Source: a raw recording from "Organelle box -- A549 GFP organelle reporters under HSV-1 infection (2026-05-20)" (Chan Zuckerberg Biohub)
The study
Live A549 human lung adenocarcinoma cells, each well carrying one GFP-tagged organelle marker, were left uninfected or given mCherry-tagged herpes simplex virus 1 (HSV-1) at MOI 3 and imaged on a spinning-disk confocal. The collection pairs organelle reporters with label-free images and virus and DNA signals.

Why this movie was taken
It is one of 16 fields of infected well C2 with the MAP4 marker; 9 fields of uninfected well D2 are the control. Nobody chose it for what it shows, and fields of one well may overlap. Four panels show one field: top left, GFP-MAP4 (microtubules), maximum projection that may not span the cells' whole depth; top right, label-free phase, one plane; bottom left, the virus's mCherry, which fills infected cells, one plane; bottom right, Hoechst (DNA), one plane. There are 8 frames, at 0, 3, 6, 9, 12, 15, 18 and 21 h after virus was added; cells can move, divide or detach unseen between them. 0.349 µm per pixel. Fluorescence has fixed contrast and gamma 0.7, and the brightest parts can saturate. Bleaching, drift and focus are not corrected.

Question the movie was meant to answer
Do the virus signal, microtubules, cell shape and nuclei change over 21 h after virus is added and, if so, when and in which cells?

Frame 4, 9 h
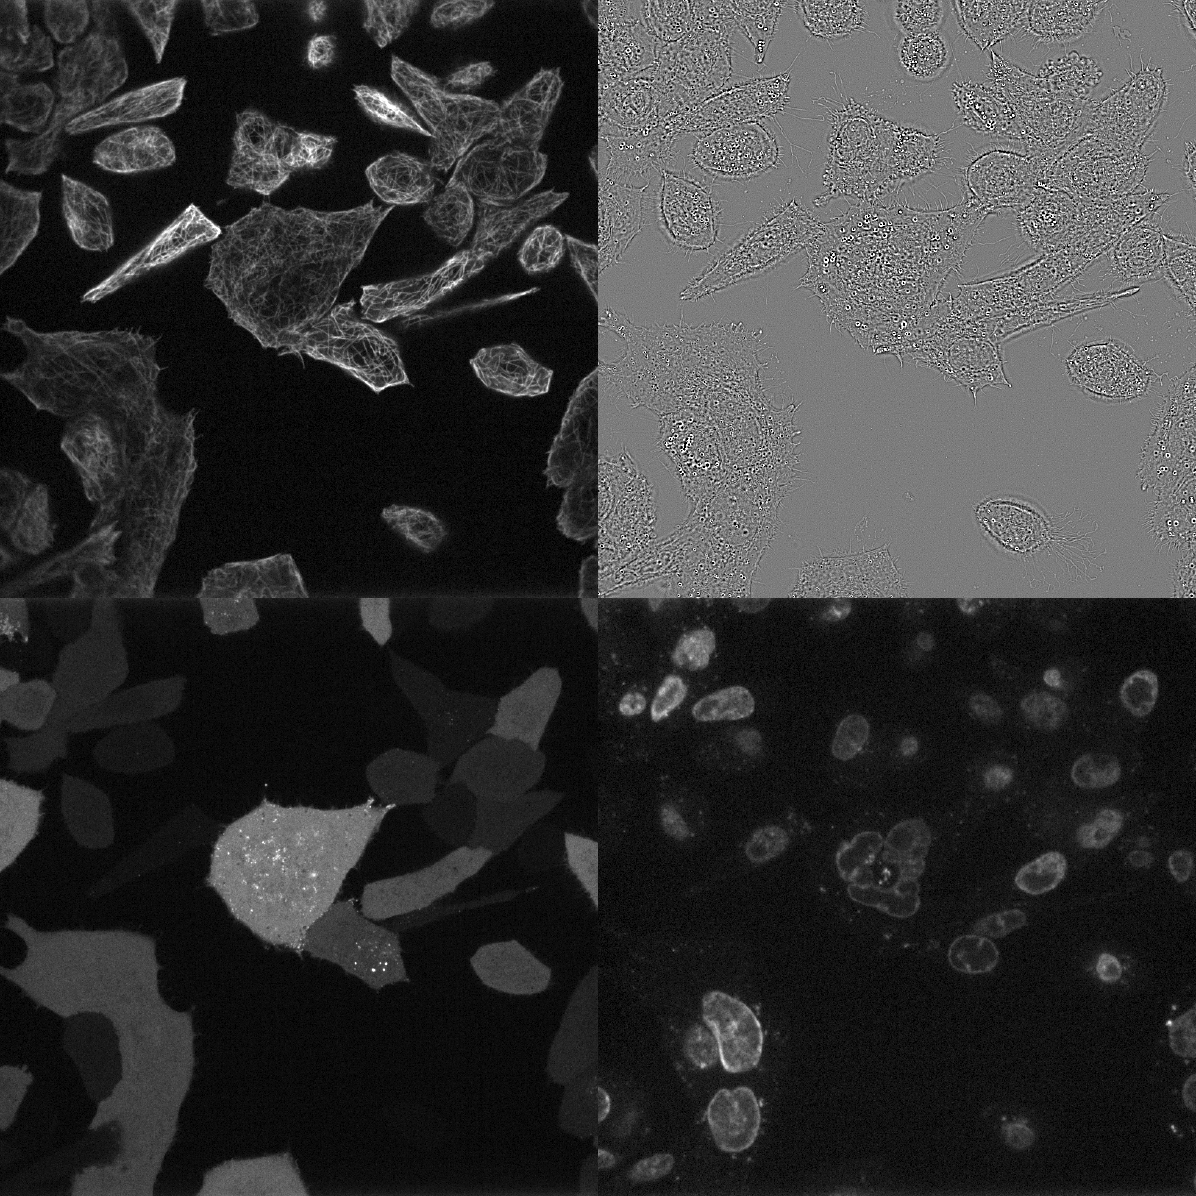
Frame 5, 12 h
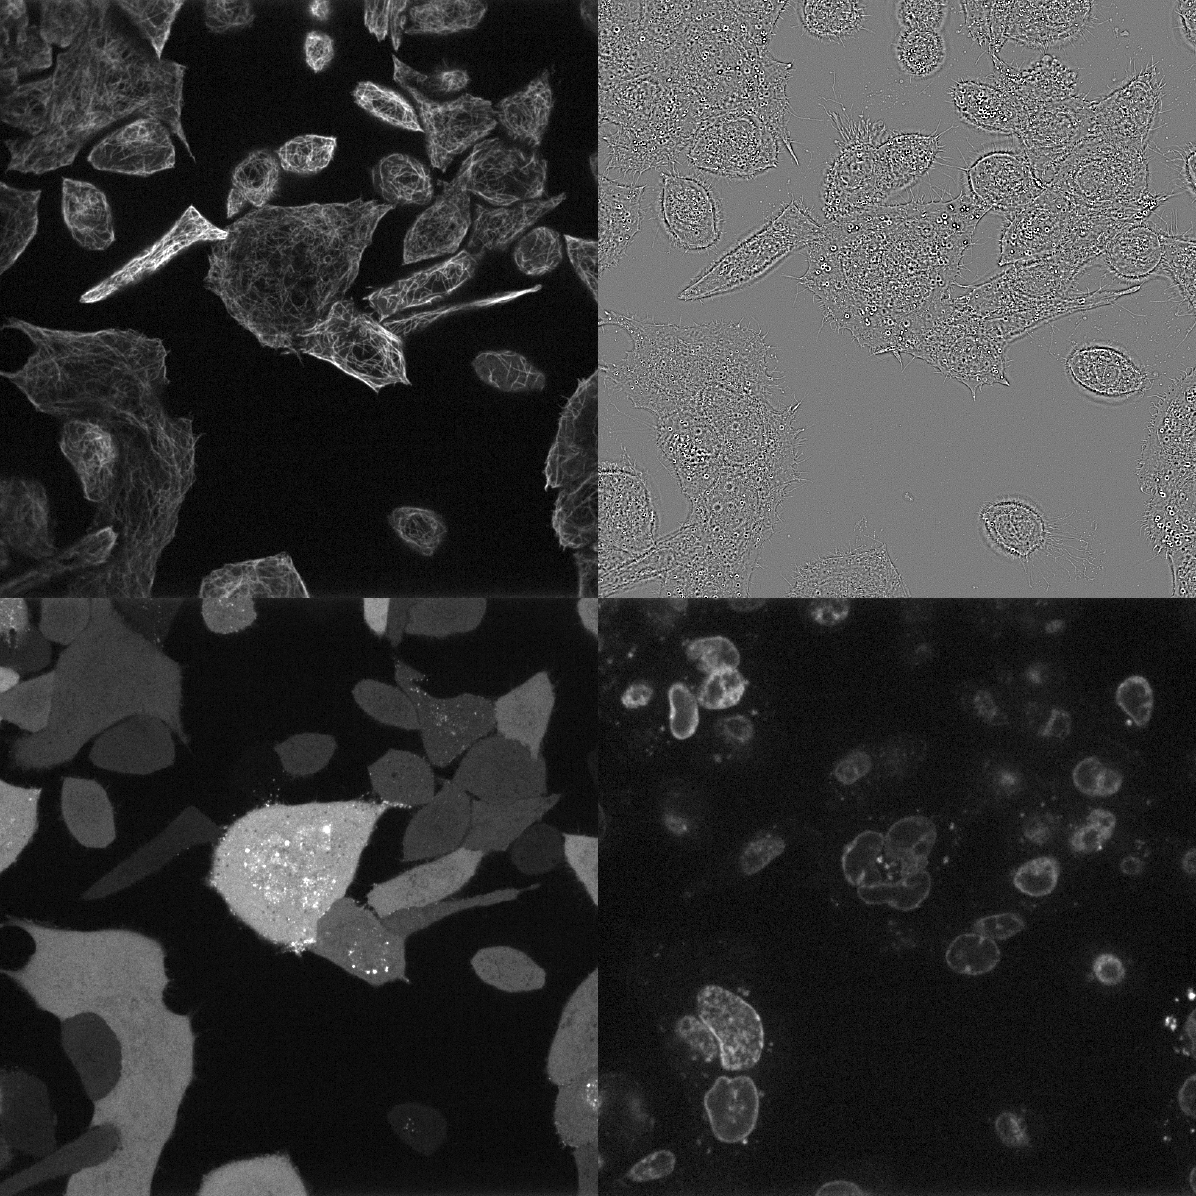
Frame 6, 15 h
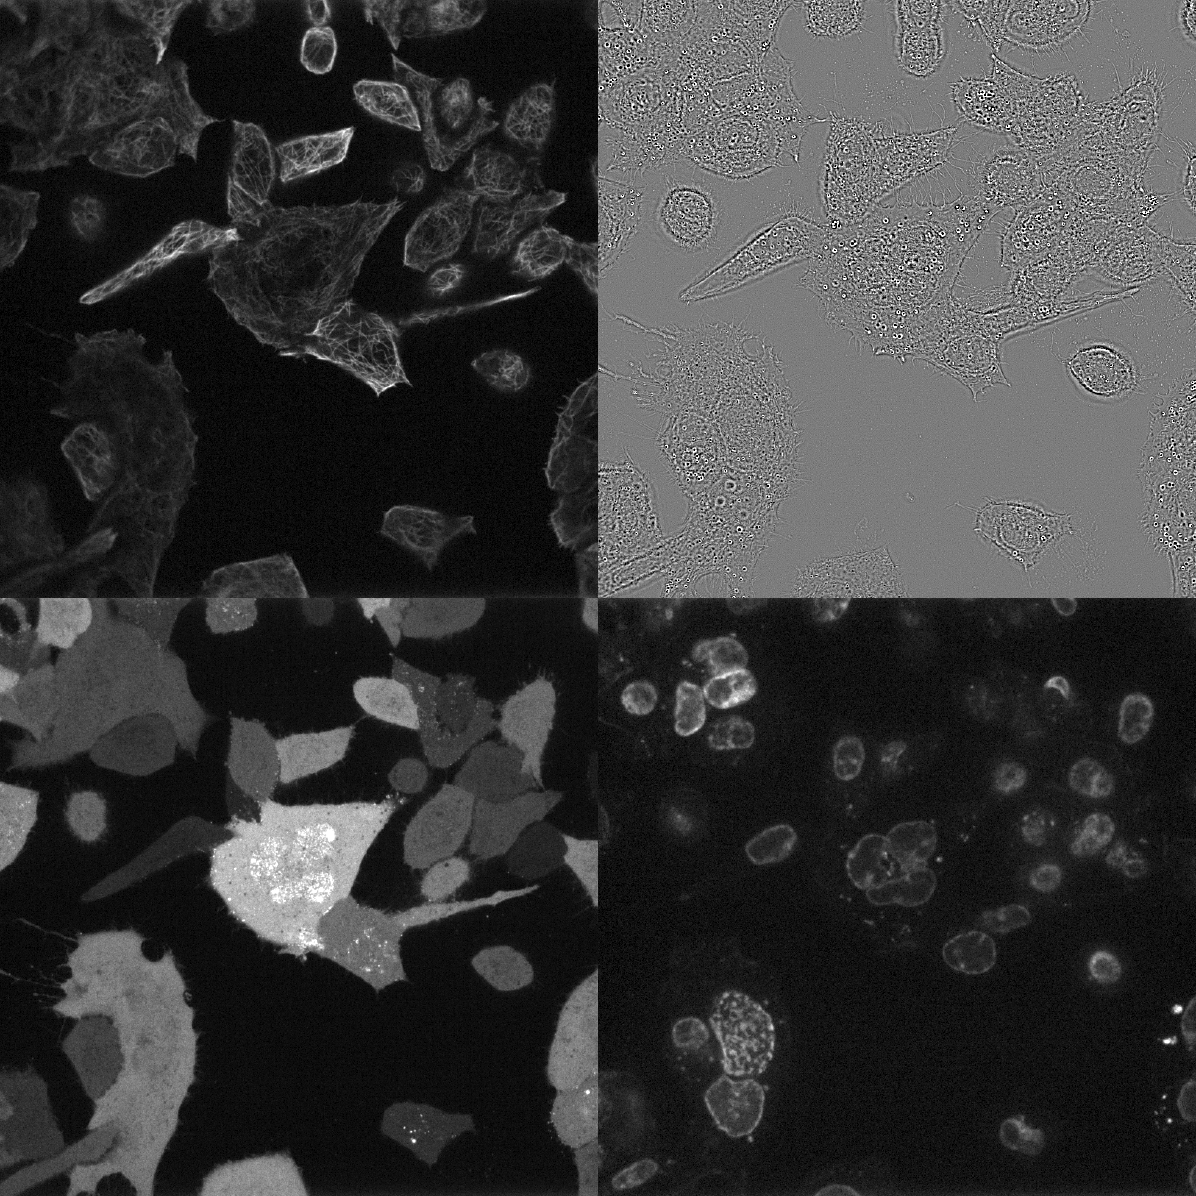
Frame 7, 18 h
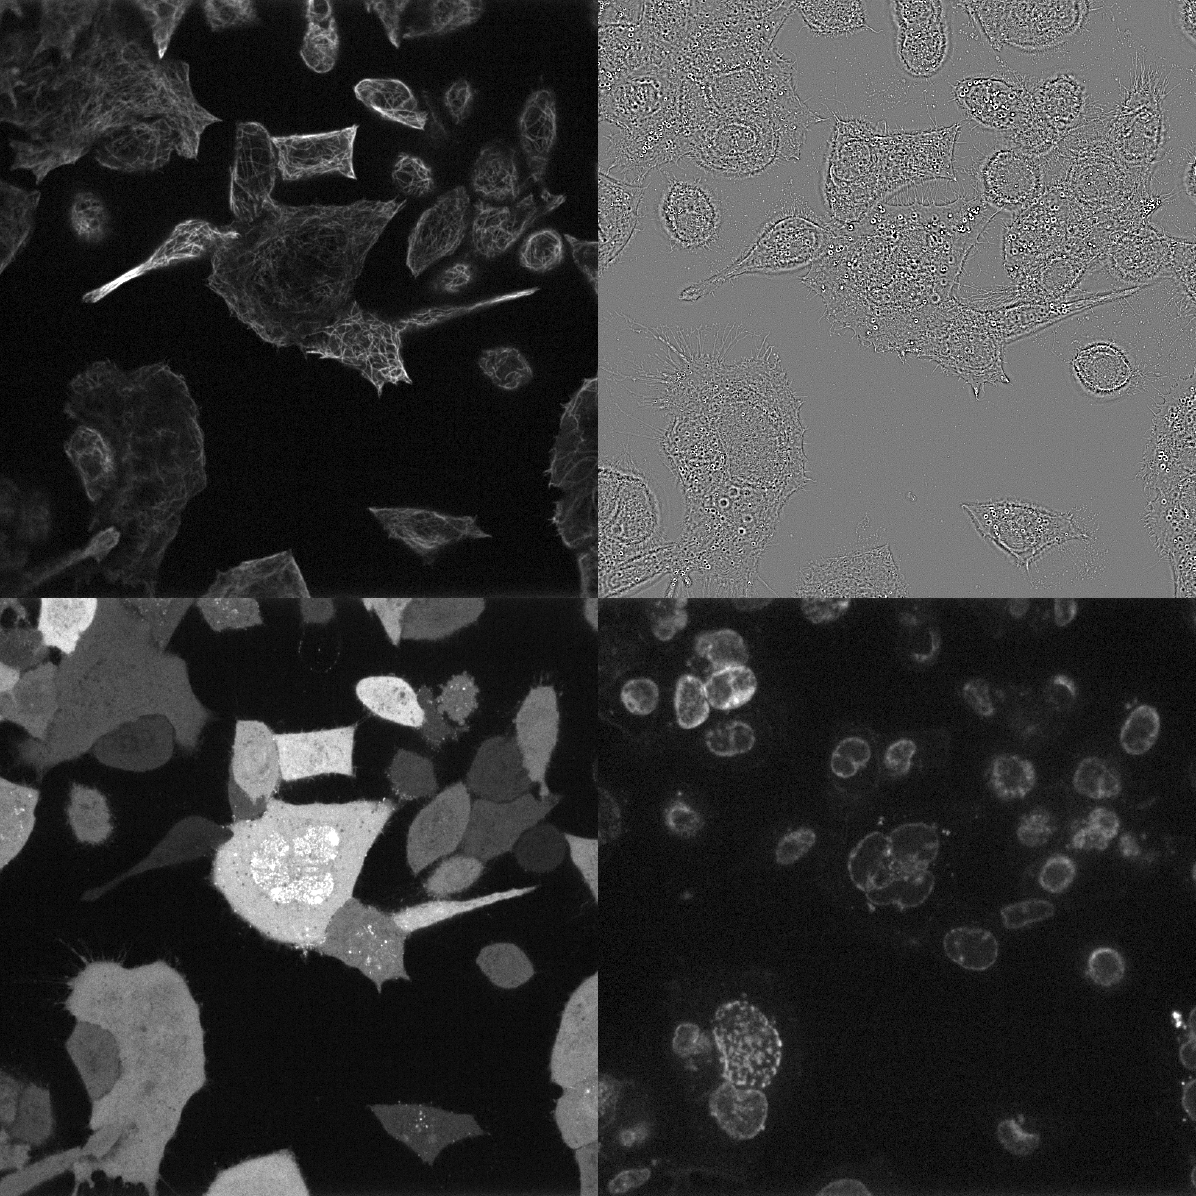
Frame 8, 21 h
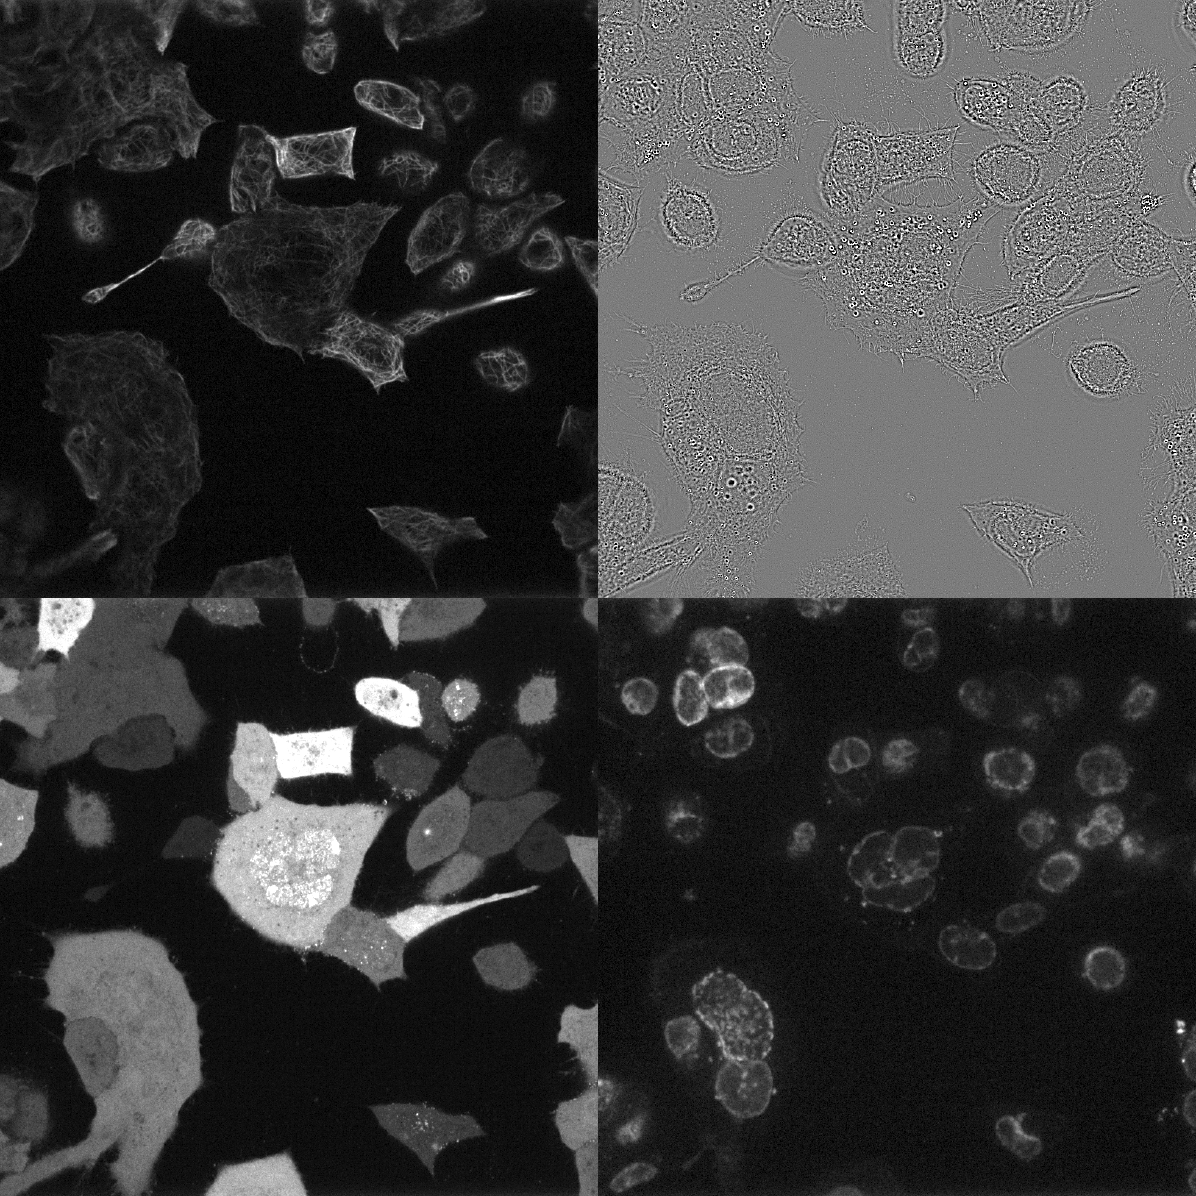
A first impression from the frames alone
Granular nuclear mCherry builds up in one cell and does not follow total reporter level. Seen: the leader has scattered cytoplasmic puncta at 9 h. Coarse puncta collect over its nuclei at 12 h, and dense granules fill three nuclear outlines at 15-21 h while scattered and marginal puncta become fewer. The large flat cells also turned on by 6 h and are strongly positive, but their nuclear region stays even or slightly darker and mottled. The angular and oval cells that pass the leader in brightness show no comparable nuclear pattern. Known: HSV-1 capsids assemble in nuclei. Inference: nuclear retention of a tagged viral product may depend on a late stage, genome load or an egress block specific to this cell, and not on the amount of reporter. The fusion partner of mCherry is not stated, so aggregates remain possible.

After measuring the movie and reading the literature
Red virus granules fill one syncytium's nuclei
In one herpes-infected lung cell with several nuclei, red granules carrying the virus's label fill the nuclei from about 15 hours, while four other nuclei at least as red and in similar focus stay almost even; a minority of other cells show sparser nuclear spots.

What decides the identity of these granules cannot be tested here: the mCherry fusion partner is not stated, and there is no z-stack, capsid stain or lamin marker. What can be tested is where and when they appear.

The broad multinucleated cell does what the first reader saw. Its mCherry is diffuse with scattered puncta at 9 h, coarse spots gather over the nuclei at 12 h, and dense granules fill the Hoechst-outlined nuclei from 15 h. The bright share of nuclear area grows from 2% at 6 h to 29% at 18 h, while bright cytoplasm falls to 0.2% by 21 h. Medians differ by only 15%, so granules lie on a diffuse pool. Clipping of up to 14% of nuclear pixels flattens them; neither projection nor averaging made them, since mCherry is a single slice.

Two parts need correcting. It is not unique in kind: the neighbouring cell and a minority in three other infected fields have nuclear spots; the one uninfected field has none. At 21 h the leader has the highest bright fraction of 87 nuclei, 0.35, but two others reach 0.32. It leads clearly in total granule area, not in granule fraction, where it is 13th. And the large flat cells are a poor control, with about half its reporter.

Reporter level alone does not explain it. Among five other nuclei at least nearly as bright, unsaturated and comparably focused, four are almost even, one of them multinucleated; the fifth has discrete foci. The cut-offs were chosen afterwards, and all fields share a well. Timing is less clear. Only four tracked nuclei were on by 6 h. Two of these have raised nuclear signal, though only the leader's is densely granular. Timing is therefore not excluded.

The likeliest answer, inferred, is capsids or capsid-protein aggregates collecting where host chromatin has withdrawn. Free mCherry aggregating or concentrating in replication compartments is a serious rival: N/C is near 1 and some nuclei brighten smoothly. Genome load, fusion and an egress block are untested.

The literature makes this ordinary. Fluorescent VP26 gives grainy and aggregated nuclei, depending on tag, cell type and stage, with fewer cytoplasmic capsids in an aggregate-forming strain (PMC3432071). VP26-mCherry capsids concentrate in chromatin-empty regions (PMC8673650), and a review treats such assemblies as dead ends (PMC4664988). What is left is a live sequence in one A549 syncytium. The deciding step is to identify the virus construct, then z-stacks with VP5 and lamin staining.

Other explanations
1. Free mCherry aggregating, or concentrating in replication compartments, without capsids (about 27%).
For: N/C about 1; smooth nuclear brightening in C_2_15 (217,181) and smooth compartments in C_2_15 (78,487); cytoplasmic puncta may be lysosomal.
Against: 4 of 5 bright comparable nuclei stay nearly even.

2. Timing: early-infected cells reach this state and the rest are younger or out of plane (overlaps the best explanation; not excluded).
For: the leader is among the earliest; bright fraction is raised in 2 of 4 early tracked nuclei.
Against: dense granules in only 1 of those 4 by 21 h.

3. Mixed virus stock or recombinants (about 8%).
For: punctate and diffuse cells lie side by side. No sequence or stock data.

4. Granules above or below the nuclei (about 6% for the leader).
Against: they follow three nuclear outlines over three frames. But each channel is one plane. In C_2_5 (410,319) spots sit off the nuclei at 21 h, so some overlap calls elsewhere are false.

5. Imaging or processing artefact (about 2%).
mCherry and Hoechst are single slices, not projections, and no averaging over time is described, so projection is not the cause. Downsizing and gamma cannot create one cell's granules. Display clipping merges and flattens them. Bleed-through is unlikely: red-Hoechst pixel correlation 0.20-0.27, GFP in granules not above cytoplasm. Hoechst is higher in granule than other pixels (37-38 against 26-28), which partly reflects nucleus against cytoplasm. The uninfected field is blank.

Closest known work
Nearest: PMC3432071 (Nagel 2012; opened, partly read). Same: fluorescent HSV-1 VP26 gives none/single/grainy/aggregated nuclear patterns; such aggregates appear later with wild type and mRFP-VP26 too; fewer cytoplasmic capsids with the aggregate-forming GFP strain; dependence on tag, cell type and stage. Different: Vero and RPE cells, known tag, scored in fixed cells, no diffuse whole-cell reporter. Left as new: only the live 3-hourly sequence in one A549 syncytium beside bright cells without granules.

PMC8673650 (opened at passages). HSV-1 VP26-mCherry with Hoechst on a spinning disk, capsids in chromatin-empty regions; Vero cells, 4-12 h.

PMC4664988 (review; opened at passages). Capsid-protein 'assemblons' as dead-end aggregates, also in wild-type infection.

PMC6570482 (opened at passages). Large cell-to-cell variation and nuclear ICP4 foci; not mCherry granules.

PMC12204162 (opened at passages) and PMC2752995 (abstract opening only). VICE nuclear aggregates; chaperone-based.

PMC2913958 (abstract opening only). Mutant capsids aggregate in nuclei when VP26 is altered.

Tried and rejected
- First nucleus/ring screen: background in the rings gave N/C up to 15 and passed uninfected nuclei. Redone.
- Texture relative to the median: dominated by dim cells and bright neighbours; ranked the visible leader low.
- The bright fraction recovers the leader but does not separate grains from smooth brightening (C_2_15 (217,181)), and cannot score cells near the display ceiling. Hence the grain test, which in turn ranks the leader only 13th of 87 by fraction.
- Spots per area do not separate the leader (5.4-7.6 per 1000 px against about 2-24 elsewhere); dense, saturated grains merge.
- 'Only one cell' rejected: usually 2-6 nuclei per field and time at 12-21 h have at least 5 spots, some of them edge or overlap calls.
- 'Time since onset does not explain it', which I first held from cells chosen by eye, was weakened after tracking.
- A strict focus cut (rim >1.05) left no bright control, and would exclude the leader itself (1.04); it was relaxed to 0.97.
- Not possible: tracking single granules at 3 h, or a z check.

